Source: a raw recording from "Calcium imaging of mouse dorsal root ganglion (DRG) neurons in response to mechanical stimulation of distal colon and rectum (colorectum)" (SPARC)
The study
The authors record calcium signals in thoracolumbar and lumbosacral DRGs, ex vivo and still connected to the colorectum, during mechanical stimulation (distension, mucosal shear) and then chemical stimulation, to characterise colorectal afferents and map where they lie.

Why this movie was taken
It is one of many routine recordings, not chosen for what it shows, and may be uneventful. It films the L2 DRG of mouse 20200825 (zymosan group; sex and age not given). VGLUT2 neurons express GCaMP6f (brighter when calcium rises); only a small share of a ganglion's neurons serve the colon. The stimulus, read from the file name, is probably graded colorectal distension (15 to 60 mmHg); onset times are not recorded. Left: widefield fluorescence, reduced in size. Right: same field, aligned, each spot's rise over baseline relative to its surroundings (black none, white 6%), lightly smoothed; it hides field-wide changes, and focus shifts, movement or debris can light it up. Rings or crescents there when tissue shifts are probably dust. 175 frames, one in 7 of 1225, so brief events can be missed. No time stamps (complete recordings in the series last about 30 to 35 s) or scale.

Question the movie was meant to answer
Do any neurons in this ganglion change calcium during the recording, which ones, and when?

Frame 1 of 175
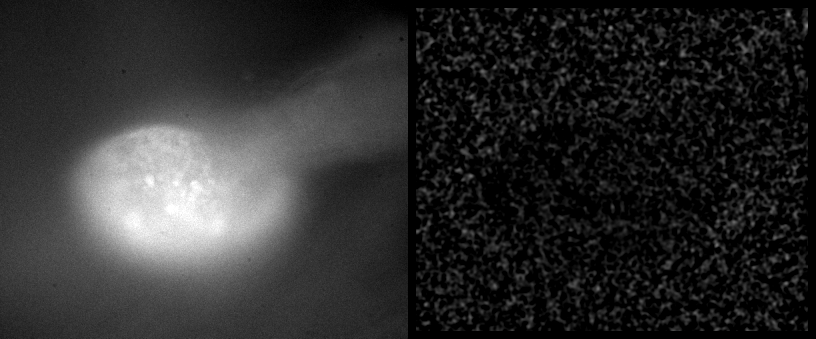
The L2 ganglion holds the cell bodies of sensory neurons whose axons run out to the body and in to the spinal cord. Most are expected to serve skin, muscle and other viscera, with only a few reaching the colorectum, probably by the lumbar splanchnic route. When the gut wall is stretched, mechanically gated channels in a colonic ending depolarise it, and spikes travel up the axon to the soma. There, voltage-gated calcium channels open and GCaMP6f brightens, decaying over a fraction of a second to seconds once firing stops. The probable graded distension would test which somata respond, and at what load; zymosan, used in other work to sensitise colonic afferents, could lower thresholds.

For now the ganglion appears at rest. It glows as a dense oval mass continuous with a dimmer nerve or root trunk, as expected if GCaMP6f fills the packed somata and, more thinly, their axons. A few somata stand out near the middle, but this steady brightness could reflect high indicator expression, raised resting calcium or better focus, so it does not show firing. The change map has only fine grain, weakest over the bright ganglion, and no soma-sized rise. Deep or out-of-focus neurons could still be active unseen.

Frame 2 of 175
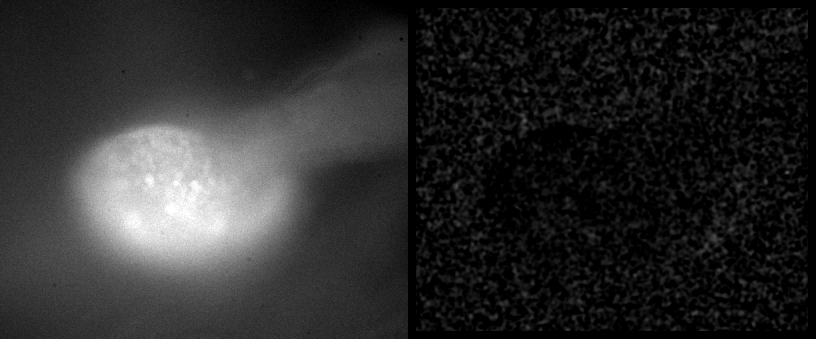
The ganglion stays quiet: no neuron raises its calcium enough to stand out from its neighbours. The same few bright somata near the middle hold their brightness and place, and the change map over the ganglion and trunk has only fine grain, fainter than before, with no lasting soma-sized patch.

If this is a full-length recording, only about 0.2 s has passed. GCaMP6f reports a burst of spikes within roughly that time in other neurons, so a strong discharge in a well-focused soma should have begun to show. Single spikes, or firing in deeper cells, could still be lost in the glow. The silence probably means that distension has not started or is below threshold for any colonic afferents in view, but one short interval cannot tell these apart.

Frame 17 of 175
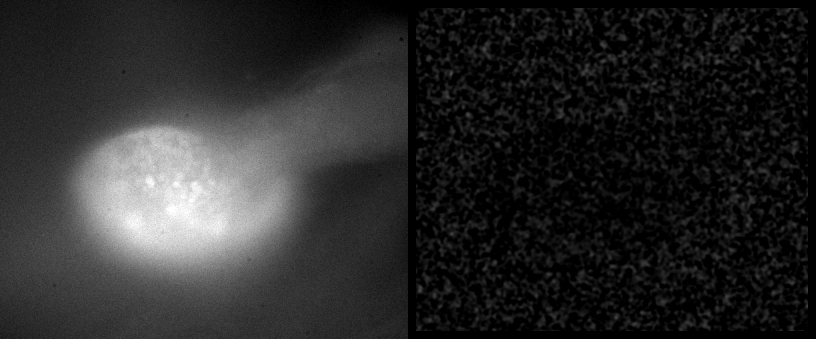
The ganglion is nudged as a whole while its neurons stay quiet. At about frame 8 the somata and the trunk jump together by roughly a tenth of a soma's width, then stay displaced, while dust on the optics does not move, so the tissue itself has shifted. The start of a distension step tugging on the attached nerves is a likely cause; a disturbance of the bath or tissue would look the same.

No soma shows a calcium rise that outlasts the grain, before or after the jump. The whole ganglion's glow sinks by about 2%, the opposite of a shared calcium rise and probably bleaching. If this is a full-length recording, about 3 s have passed, and more than 1 s since the jump. In other work on mouse colorectum, distension was given as 5-s steps of 15, 30, 45 and 60 mmHg, and low-threshold afferents answered every step [PMC6513768]. If this is such a step, no sustained low-threshold response has appeared in a focused soma. Brief spikes and deep cells could still be missed.

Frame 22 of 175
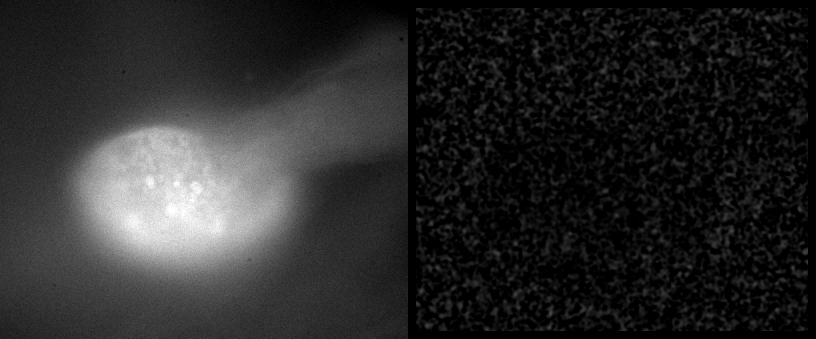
The ganglion holds its displaced position and its neurons stay at rest, with no soma raising its calcium above the grain. The bright cells near the middle keep their places and relative brightness. A weak haze beyond the trunk side fades within a frame or two and has no cell shape.

If this is a full-length recording, this adds about 1 s of silence, roughly 4 s in all. Such quiet is normal for this tissue: in live mice only about 5% of DRG somata fluctuated without a stimulus [PMC5898788], and these neurons have almost no synapses on one another that could spread activity. A colonic afferent would therefore probably light up as an isolated soma. None has. If the sustained shift marks a distension step, the pressure is probably still below threshold for the cells in focus, or none of them serves the colon.

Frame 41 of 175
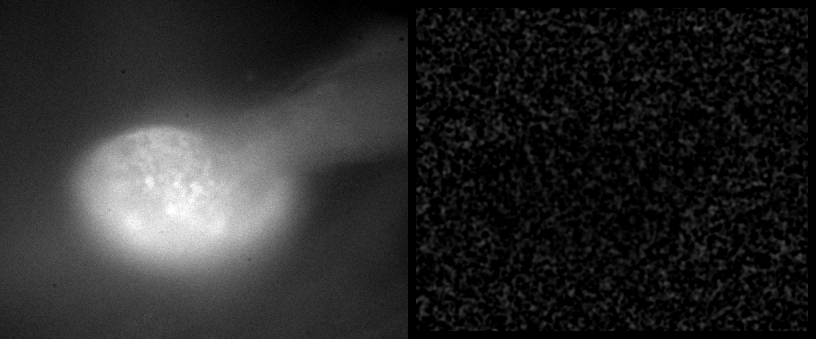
The ganglion relaxes to its resting place and is then displaced again, without any neuron answering. The first displacement lasts until about frame 33 and is undone by about frame 37; near frame 41 the tissue jumps the same way a second time. No soma raises its calcium in a patch that persists through the hold, the release or the new jump.

If this is a full-length recording, about 7 to 8 s have passed, and the first hold lasted 4 to 5 s. That is close to the 5-s pressure steps used in other work on mouse colorectum [PMC6513768], so the two jumps are probably the first two steps of a distension series transmitted along the nerves, though nothing here reports pressure. Many colonic stretch afferents have low thresholds and keep firing, with some adaptation, while the wall stays stretched. A soma of that kind in focus should have held a raised signal over many of these frames. Its absence points to no such cell in view; high-threshold afferents would probably stay silent at the lowest pressure anyway.

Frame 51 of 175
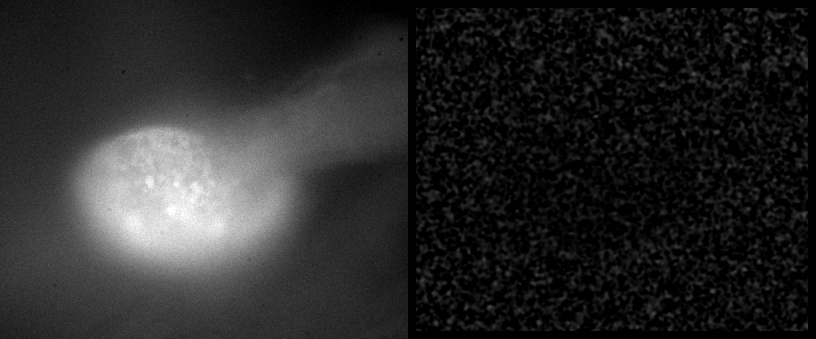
The ganglion stays in its second displacement, slightly larger than the first, and its neurons stay at rest: no soma gains a calcium rise that lasts from one frame to the next. A larger pull would suit a higher distension step, but the difference is small. The bright cells near the middle keep much the same relative brightness.

The nerve or root trunk shows only the same shifting grain, but this is weak evidence that its axons are silent. Spikes in thin axons probably admit far less calcium than spikes in a soma, and the trunk is blurred, so sparse afferent traffic could pass unseen. The quiet somata are the better test. If this is a full-length recording, they have now been silent for about 9 to 10 s, including about 2 s of this second hold. In other work high-threshold colorectal afferents begin to answer at 30 mmHg [PMC6513768], so if this is the second step of such a series, some of them should already be firing.

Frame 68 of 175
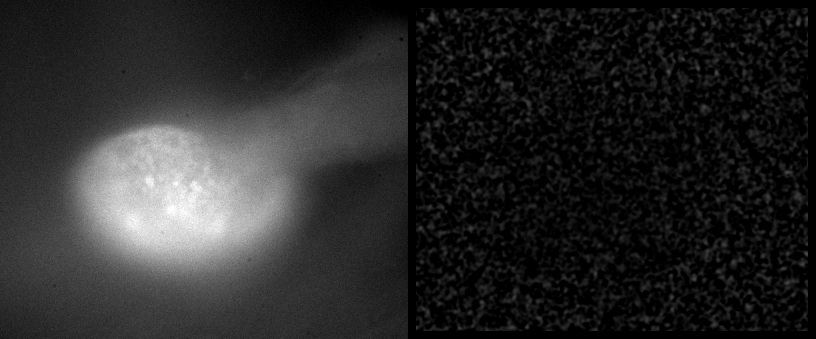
The ganglion completes its second hold and begins to relax, with no soma raising its calcium in a patch that lasts. It stays displaced until about frame 65 and is most of the way back by frame 68, so this hold lasted about as long as the first. The bright cells near the middle keep their relative brightness through the release. A faint patch beyond the ganglion on the trunk side has gone by the next frames and lies where no soma is visible.

If this is a full-length recording, about 12 to 14 s have passed. Two equal holds of about 4 to 5 s look like a programmed stimulus, which makes an undelivered distension less likely as the reason for the silence. Anatomy offers another: tracing from the mouse distal colon labels mostly L6 neurons, far fewer at T13 to L1, and tracing from the proximal colon labels none at L2 [PMC11263295]. This ganglion may therefore hold only a handful of colonic somata, perhaps none in the focal plane. Even if zymosan has lowered thresholds, it would not make neurons that serve skin or muscle respond to gut stretch.

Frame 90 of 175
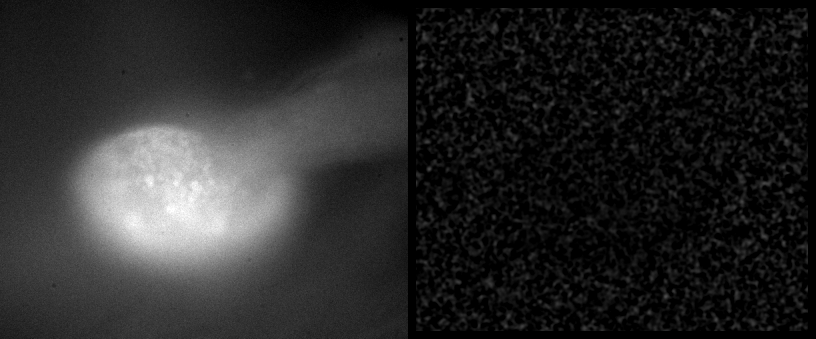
The ganglion comes back to rest and stays there past the midpoint of the recording, with its neurons still silent. The return is complete by about frame 70, no soma raises its calcium in a lasting patch, and the bright cells near the middle keep their places and relative brightness. The change map would miss a rise shared by the whole ganglion, but the direct view is steady to within about half a percent, so a large synchronous calcium rise, such as widespread depolarisation would cause, is unlikely.

The first two jumps came 33 frames apart, so a third step at the same spacing was due near frame 74. The tissue does not move then. Either that step was not delivered, or it did not pull on this ganglion. If this is a full-length recording, about 15 to 18 s have passed. Neurons released from stretch also show no after-response. Weak or deep responses could still be hidden in the ganglion's glow.

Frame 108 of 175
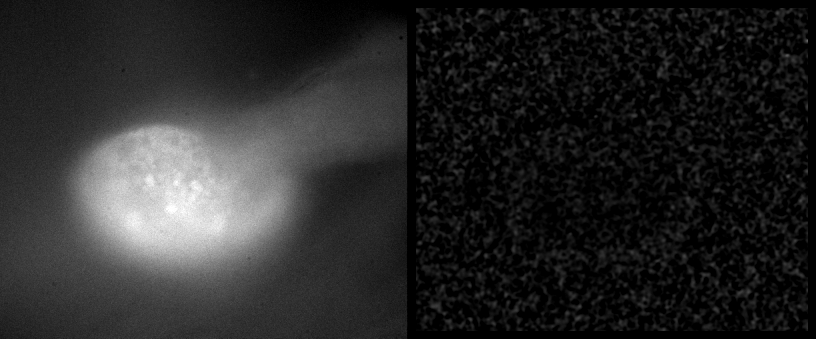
The ganglion is displaced for a third time, at about frames 107 to 108, with no soma gaining a calcium rise. The somata move together by nearly a tenth of a soma's width, the same way as in the earlier jumps, and the dim glow around the ganglion drops by 2 to 3% while the ganglion itself loses under 1%. A mechanical shift of the tissue explains such a step better than neurons starting to fire.

The onset comes 99 frames after the first jump, three times the earlier spacing, so it falls where a fourth step of the series would be expected, probably the highest pressure. If this is a full-length recording, the total is now roughly 18 to 22 s. A missing indicator is an unlikely reason for silence: VGLUT2 is expressed by virtually all mouse colorectal DRG neurons [PMC4693284], and the whole ganglion glows. A subtler limit is that a sensory soma sits on a side branch off its axon, so spikes can pass toward the cord without always fully invading it. Such failures would probably weaken a response rather than abolish it during sustained firing.

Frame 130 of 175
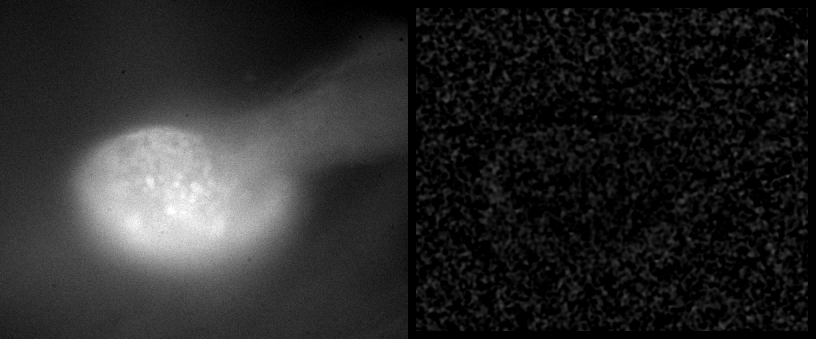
The ganglion is held in its third displacement through these frames and still shows no individual calcium response: no soma-sized rise persists, and the bright cells near the middle keep their relative brightness. The change map is raised around most of the ganglion's rim and darker just outside it, a pattern that has lasted since the tissue shifted. It follows the tissue boundary rather than any cell, and the glow outside is several percent dimmer beside the trunk than before the shift, so displacement or a focus change explains it better than firing. A small shared calcium rise cannot be fully excluded, because the map compares each spot with its surroundings, but the ganglion's centre is about 1% dimmer than before, not brighter.

If this hold is the strongest distension step, it is the best test in the recording, since high-threshold colonic afferents should be recruited. If this is a full-length recording, about 22 to 26 s have passed, including about 4 s of this hold, without a detectable colonic afferent.

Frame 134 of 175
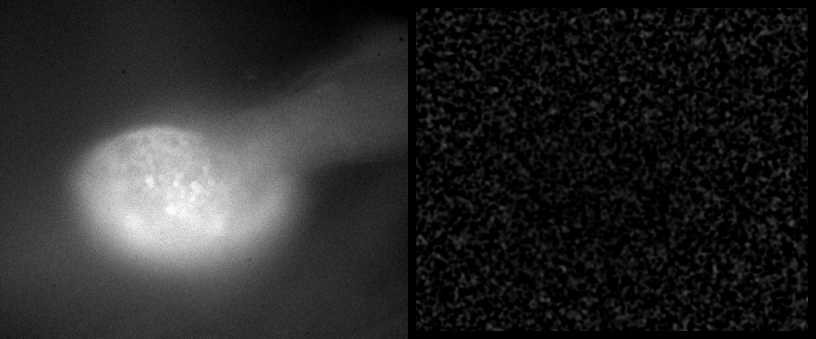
The ganglion is being released from its third displacement and its neurons remain at rest. By frame 134 the tissue is more than halfway back, no soma raises its calcium in a lasting patch, and the bright cells near the middle keep their relative brightness. The pattern along the ganglion's margin fades as the tissue returns, which ties it to the movement. The hold lasted about 25 frames, like the two before it.

A shared calcium rise could also decay this fast, since GCaMP6f dims within a fraction of a second to a second or so after a short burst. However, DRG somata have almost no synaptic coupling to make them fire together, and no individual cell stood out while the pattern was present, so firing remains the weaker explanation. If this is a full-length recording, about 23 to 27 s have passed. Three holds of equal length make a programmed distension the likely cause of the movement, so the silence is better explained by a lack of responsive colonic neurons in focus than by an absent stimulus.

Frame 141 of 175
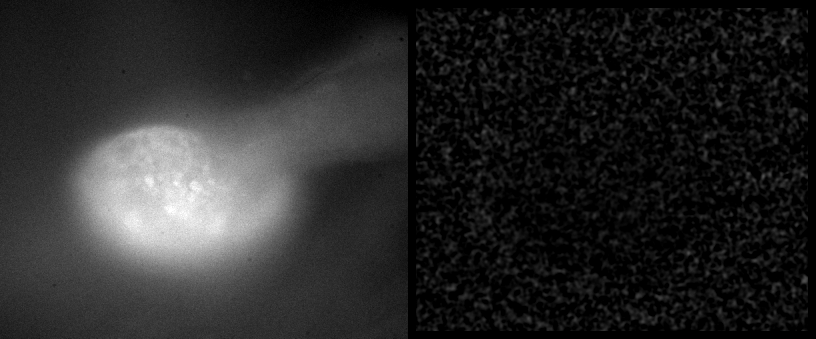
The ganglion settles back to rest by about frame 137, with no soma raising its calcium in a lasting patch during or after the release. The bright cells near the middle keep their relative brightness. The faint raised speckle near the trunk's lower edge appears to lie just outside the tissue, where the dim surroundings regain brightness as the ganglion returns, so movement or focus fits better than axonal firing.

The expectation of isolated responders needs one qualification. In mice, inflammation of the colon increases gap-junction coupling between the satellite glia around different DRG somata and makes the neurons more excitable [PMC4602093], so neighbouring neurons might activate together. Whether zymosan in the colon does this at L2 is uncertain. Such coupling would probably show as adjacent somata brightening together, and no such cluster appears. If this is a full-length recording, about 24 to 28 s have passed without a detectable response, alone or coupled.

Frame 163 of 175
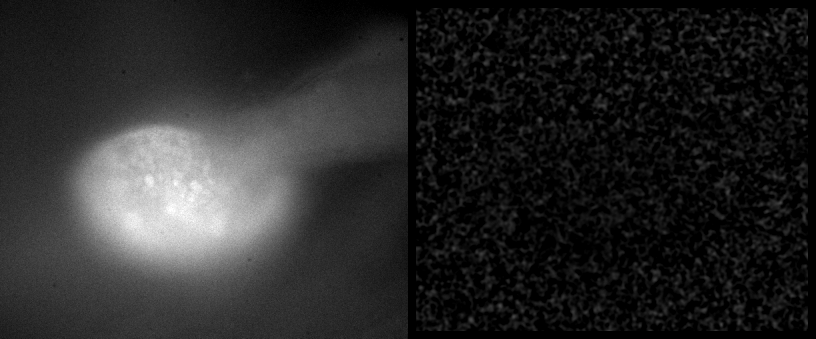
The ganglion lies still and its focused somata stay at rest, but one weak spot begins to change. From about frame 150 a faint patch just inside the blurred margin farthest from the trunk rises slowly, eases near frame 160 and starts to rise again. It is under 1% above its level before the third shift, and no cell outline is visible there. A deep neuron slowly gaining calcium is possible, but a fold of margin tissue creeping sideways is at least as likely. The tissue is not displaced now, so the patch does not coincide with a probable distension step. The speckle by the trunk's lower edge has dissolved into grain.

If this is a full-length recording, about 28 to 33 s have passed. The general silence has one more possible source. The pulses show that force probably reaches the ganglion, but not that its axons still conduct. Colonic axons arrive through fine nerves that dissection could damage, and a neuron cut off in this way would stay dark however hard the colon was stretched.

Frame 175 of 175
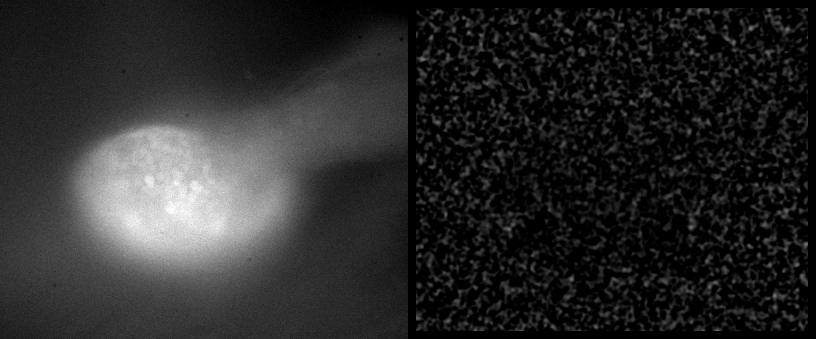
The ganglion's neurons end the recording without a clear individual calcium response. The bright cells near the middle keep their places and relative brightness. The one exception is the faint patch just inside the blurred margin farthest from the trunk. It climbs again from about frame 163, reaches about 1% above its earlier level, and is still raised when the recording stops. A short burst should have decayed within a second or so, so this course would need continued firing in a deep, out-of-focus neuron. The tissue just inward of the patch dims over the same frames, and no soma brightens there, so a slow local shift of the margin fits better and I would not count it as a responder. The stronger speckle in the final frame spreads well beyond the tissue, so it is noise rather than neural activity.

If this is full-length, the neurons in focus stayed quiet for 30 to 35 s, through three probable distension steps. They were probably not colonic, or not driven strongly enough to show. Without a recorded pressure or a known responder, this does not show that L2 lacks colonic afferents, or that zymosan failed to sensitise them.

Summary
The L2 ganglion holds sensory somata whose axons link peripheral tissues to the spinal cord. Stretch of the colon should depolarise colonic endings, and spikes reaching the soma should admit calcium and brighten GCaMP6f. Over all 175 frames (about 30 to 35 s if full-length), no neuron in focus showed a clear response. The tissue did react mechanically. The whole ganglion jumped by about a tenth of a soma's width at frames 8, 41 and 107, held for about 25 frames (4 to 5 s) each time, then relaxed. The first two onsets are 33 frames apart and the third falls 99 frames after the first; nothing moved at the slot near frame 74. Another recording of the same ganglion moves at the same frames. The holds match the 5-s pressure steps of 15, 30, 45 and 60 mmHg in other work [PMC6513768], so they are probably distension steps tugging on the attached nerves, with one step missing or not transmitted. A raised rim with darker surroundings during the third hold vanished on release, so it was movement, not firing. A faint patch inside the margin farthest from the trunk rose slowly from about frame 150 and was still raised at the end; it remains doubtful.

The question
The movie answers this partly. I saw no neuron that clearly changed its calcium, so I can name no responder or response time. A sustained soma-sized rise of about 1% during a hold should have been visible in focus, and a T13 ganglion of the same series does show many somata waxing and waning by up to about 4%. Brief bursts below about 3%, deep cells and events between the sampled frames could be missed. The brightest soma is also near the top of the display range early on. The only candidate is the late marginal patch, about 1% high, which began outside the probable steps while the tissue beside it dimmed. I would not count it. The movements make an absent stimulus less likely, but cannot separate failed conduction from a lack of colonic neurons in focus.

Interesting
1. The ganglion's three displacements are probably a mechanical record of the stimulus. I am confident of the movement and its timing, moderately so of distension as the cause. A pressure trace recorded with the images, or the same series with the nerves cut, would test it.

2. The late marginal patch could be slow activity in a deep neuron. My confidence is low, because its one-sided brightening with adjacent dimming looks like a local tissue shift. Traces from all 1225 frames with motion correction, then repeated distensions under confocal or two-photon imaging, would test whether it recurs at one soma.

3. The focused neurons show little spontaneous or evoked activity, although the mouse is in the zymosan group. In tracing work colonic neurons lie mostly at L6, with fewer at T13 to L1 [PMC11263295], so few colonic cells in view is the simplest reason. Sensitisation may also change thresholds without causing ongoing firing. My confidence is high that the focused cells lacked sustained responses and low for the reason. Retrograde tracer from the colon, control mice and longer baselines would test it.

